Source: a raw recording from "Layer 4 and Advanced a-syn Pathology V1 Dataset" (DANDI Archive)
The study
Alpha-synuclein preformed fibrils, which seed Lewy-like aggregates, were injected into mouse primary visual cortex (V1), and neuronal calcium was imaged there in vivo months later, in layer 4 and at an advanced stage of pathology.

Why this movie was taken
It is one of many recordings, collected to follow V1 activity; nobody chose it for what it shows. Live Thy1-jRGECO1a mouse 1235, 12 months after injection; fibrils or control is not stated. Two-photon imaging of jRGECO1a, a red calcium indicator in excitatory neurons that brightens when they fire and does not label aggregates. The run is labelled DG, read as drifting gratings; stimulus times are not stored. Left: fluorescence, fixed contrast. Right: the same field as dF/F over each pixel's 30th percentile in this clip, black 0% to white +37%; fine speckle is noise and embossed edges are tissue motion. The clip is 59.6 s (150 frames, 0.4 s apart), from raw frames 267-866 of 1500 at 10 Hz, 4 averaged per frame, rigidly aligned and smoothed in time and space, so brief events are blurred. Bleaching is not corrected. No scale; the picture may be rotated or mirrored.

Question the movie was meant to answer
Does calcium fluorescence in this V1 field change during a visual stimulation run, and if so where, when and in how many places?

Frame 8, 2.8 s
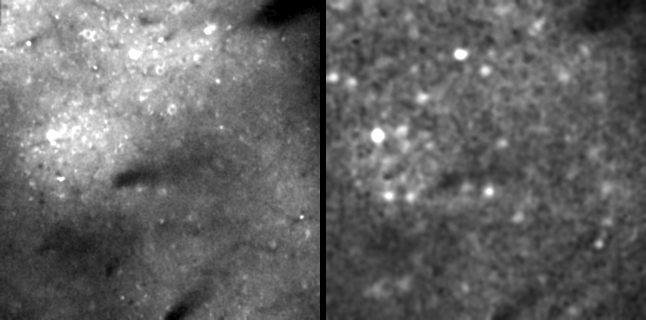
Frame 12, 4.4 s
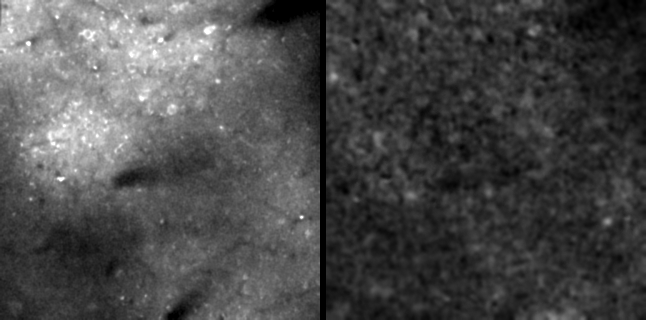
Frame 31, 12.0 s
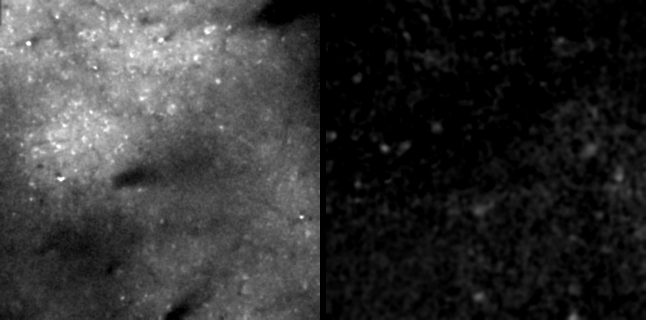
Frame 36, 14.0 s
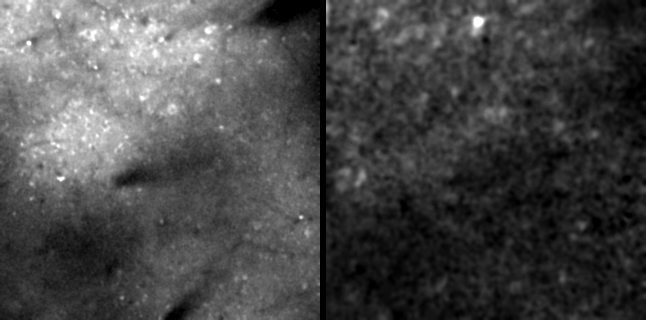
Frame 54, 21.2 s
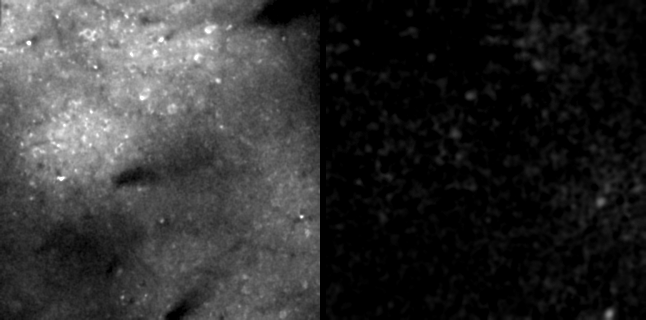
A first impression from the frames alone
A cell that fires when the population is quiet, at a fixed phase of the 4 s cycle. The site is visible at 1.6, 42.4, 50.4, 57.6 and 58.0 s, when nearly everything else is at the floor. The notes place its events near multiples of 4 s. Excitatory V1 cells with OFF or blank-phase responses are known, as are cells suppressed by contrast. A cell consistently opposed to the neuropil could also be released from inhibition. Stimulus-locked tissue motion or a small focus shift beside a bright structure could imitate this.

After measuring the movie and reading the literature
One V1 spot keeps its own stimulus timing
In one recording of mouse visual cortex, a single cell-sized spot peaked at the same point of a 4-second cycle in 15 of 15 cycles, roughly half a cycle away from the weak average rhythm of the field, but its brightest events did not favour moments when the field was quiet.

What counts against the finding comes first. The spot does not fire specifically when the population is quiet: 3 of its 6 larger unsubtracted events occur below the field's median brightness, no different from shifted data (p=0.59). The opposed timing did not recur in any of three other grating runs. The test that would decide the cause, the stimulus log with the unsmoothed 10 Hz trace, cannot be run. 

What is seen is one compact spot near the top edge with very regular timing. Its maximum falls 1.6-2.4 s into a 4 s cycle in 15 of 15 cycles, with or without subtracting the surround, and at the same phase in both halves of the clip. It holds 42% of its power at 4 s unsubtracted and 65% subtracted, against 13% for the field. The first reader had the rhythm right and the phase wrong. The spot is about 153 degrees from the field's weak 4 s component, with opposite deviations in 12 of 15 cycles. Among 97 locked sites in this movie it is the only one so strongly opposed. On slower scales it follows the field. 

Could processing have made it? Surround subtraction did make false opposite sites here, 9 of 10, but not this one. The per-pixel baseline is constant in time and cannot create a rhythm; it does blacken the dim last third, exaggerating the field's silence. Averaging four raw frames and smoothing blur each event to about a second, so transient shape is untested, and could fold a much faster rhythm down to 4 s; the matching period in grating runs only argues against that. The excerpt is 15 cycles of 37.5. No depth information exists. Motion and sharpness carry a small 4 s part at a similar phase and explain a third of the variance; removing them leaves 34-42% of power at 4 s, and there is no opposite-sign edge. A focus shift is therefore unlikely but open. 

The 4 s period is probably the stimulus: it is present in four of four grating runs from three mice, in neither of two spontaneous runs, and the field phase from recording start agrees within 0.9 s. The reading, inferred, is a cell driven by the other part of the cycle, by stimulus offset, blank or early onset. Release from inhibition is untested, and nothing links the spot to synuclein, since the injection is not stated. 

No source paper was found. The nearest opened result, ON- and OFF-responding cells in mouse V1 (PMC9072422), makes this one more example of a familiar kind.

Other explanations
1. Stimulus-locked motion or focus change, about 12%. For: y shift has 14% of its power at 4 s, phase 1.56 s, r=0.37 with the residual; image sharpness has 11-12%, phase 1.5-1.7 s, r=+0.37 with the residual but -0.26 with the raw trace; local image correlation has 8%, phase 0.11 s. Focus and shift together explain 33-34% of the variance. Against: after removing them, 42% (residual) and 34% (raw) of power remains at 4 s, phase 2.0-2.1 s; y-shift sd is 0.09 px with gradient at most 5.8% per px, far below a 5-25% rise; no opposite-sign edge (-0.020 against +0.077); 0 of 39 bright neighbours reach 0.3. A true z-shift cannot be excluded in one plane. 
2. Neuropil over-subtraction: makes false opposite-phase sites (9 of 10 in this movie failed without subtraction) but not this one, whose timing is identical with coefficient 0. About 2%. 
3. Release from inhibition or suppressed by contrast: phase allows it; events do not track a quiet field (p=0.59). About 8%. 
4. Screen light or instrument period: should be field-wide. About 2%. 
5. Synuclein effect: not testable, injection unknown. About 2%. Remainder, about 4%: other causes.

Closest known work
Nearest opened: PMC9072422 (passages). Two-photon imaging of mouse V1: OFF-only cells 55%, ON-only 27%, both 18%. Same: V1 cells in a CaMKII line responding to opposite polarity. Differs: bright/dark patch stimuli, GCaMP6s, no gratings, no fibrils. Left as new: only one further example, in an aged jRGECO1a mouse during a run labelled drifting gratings. 
PMC6181368 (opened, passages): Thy1-jRGECO1a V1 cells during drifting gratings, half-decay about 150 ms; same indicator and stimulus class; passages read show no opposite-phase cells. 
PMC8643497 (opened, passages): fibril mice with hyperreactive S1; same disease model, different area, no visual stimulus. 
PMC7092962 (not opened; opening only): grating responses by depth. 
Offset and suppressed-by-contrast V1 cells are established knowledge; searches 13, 25 and 26 returned no direct match that I opened.

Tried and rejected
Two phase clusters two seconds apart looked population-wide, but 9 of 10 early sites in this movie failed without subtraction; dropped. 'Near multiples of 4 s': rejected. Preference for quiet moments: rejected by event test (3 of 6, p=0.59), although the residual correlation was -0.38 (shift rank 0.013), falling to -0.23 without the 4 s bin, and +0.47 in the raw trace without that bin. Neighbouring-bin antiphase control: kept but weak. Following the same cell: failed. Direction tuning and fast-rise/slow-decay shape: not testable with 15 cycles, no log and smoothed 0.4 s frames.

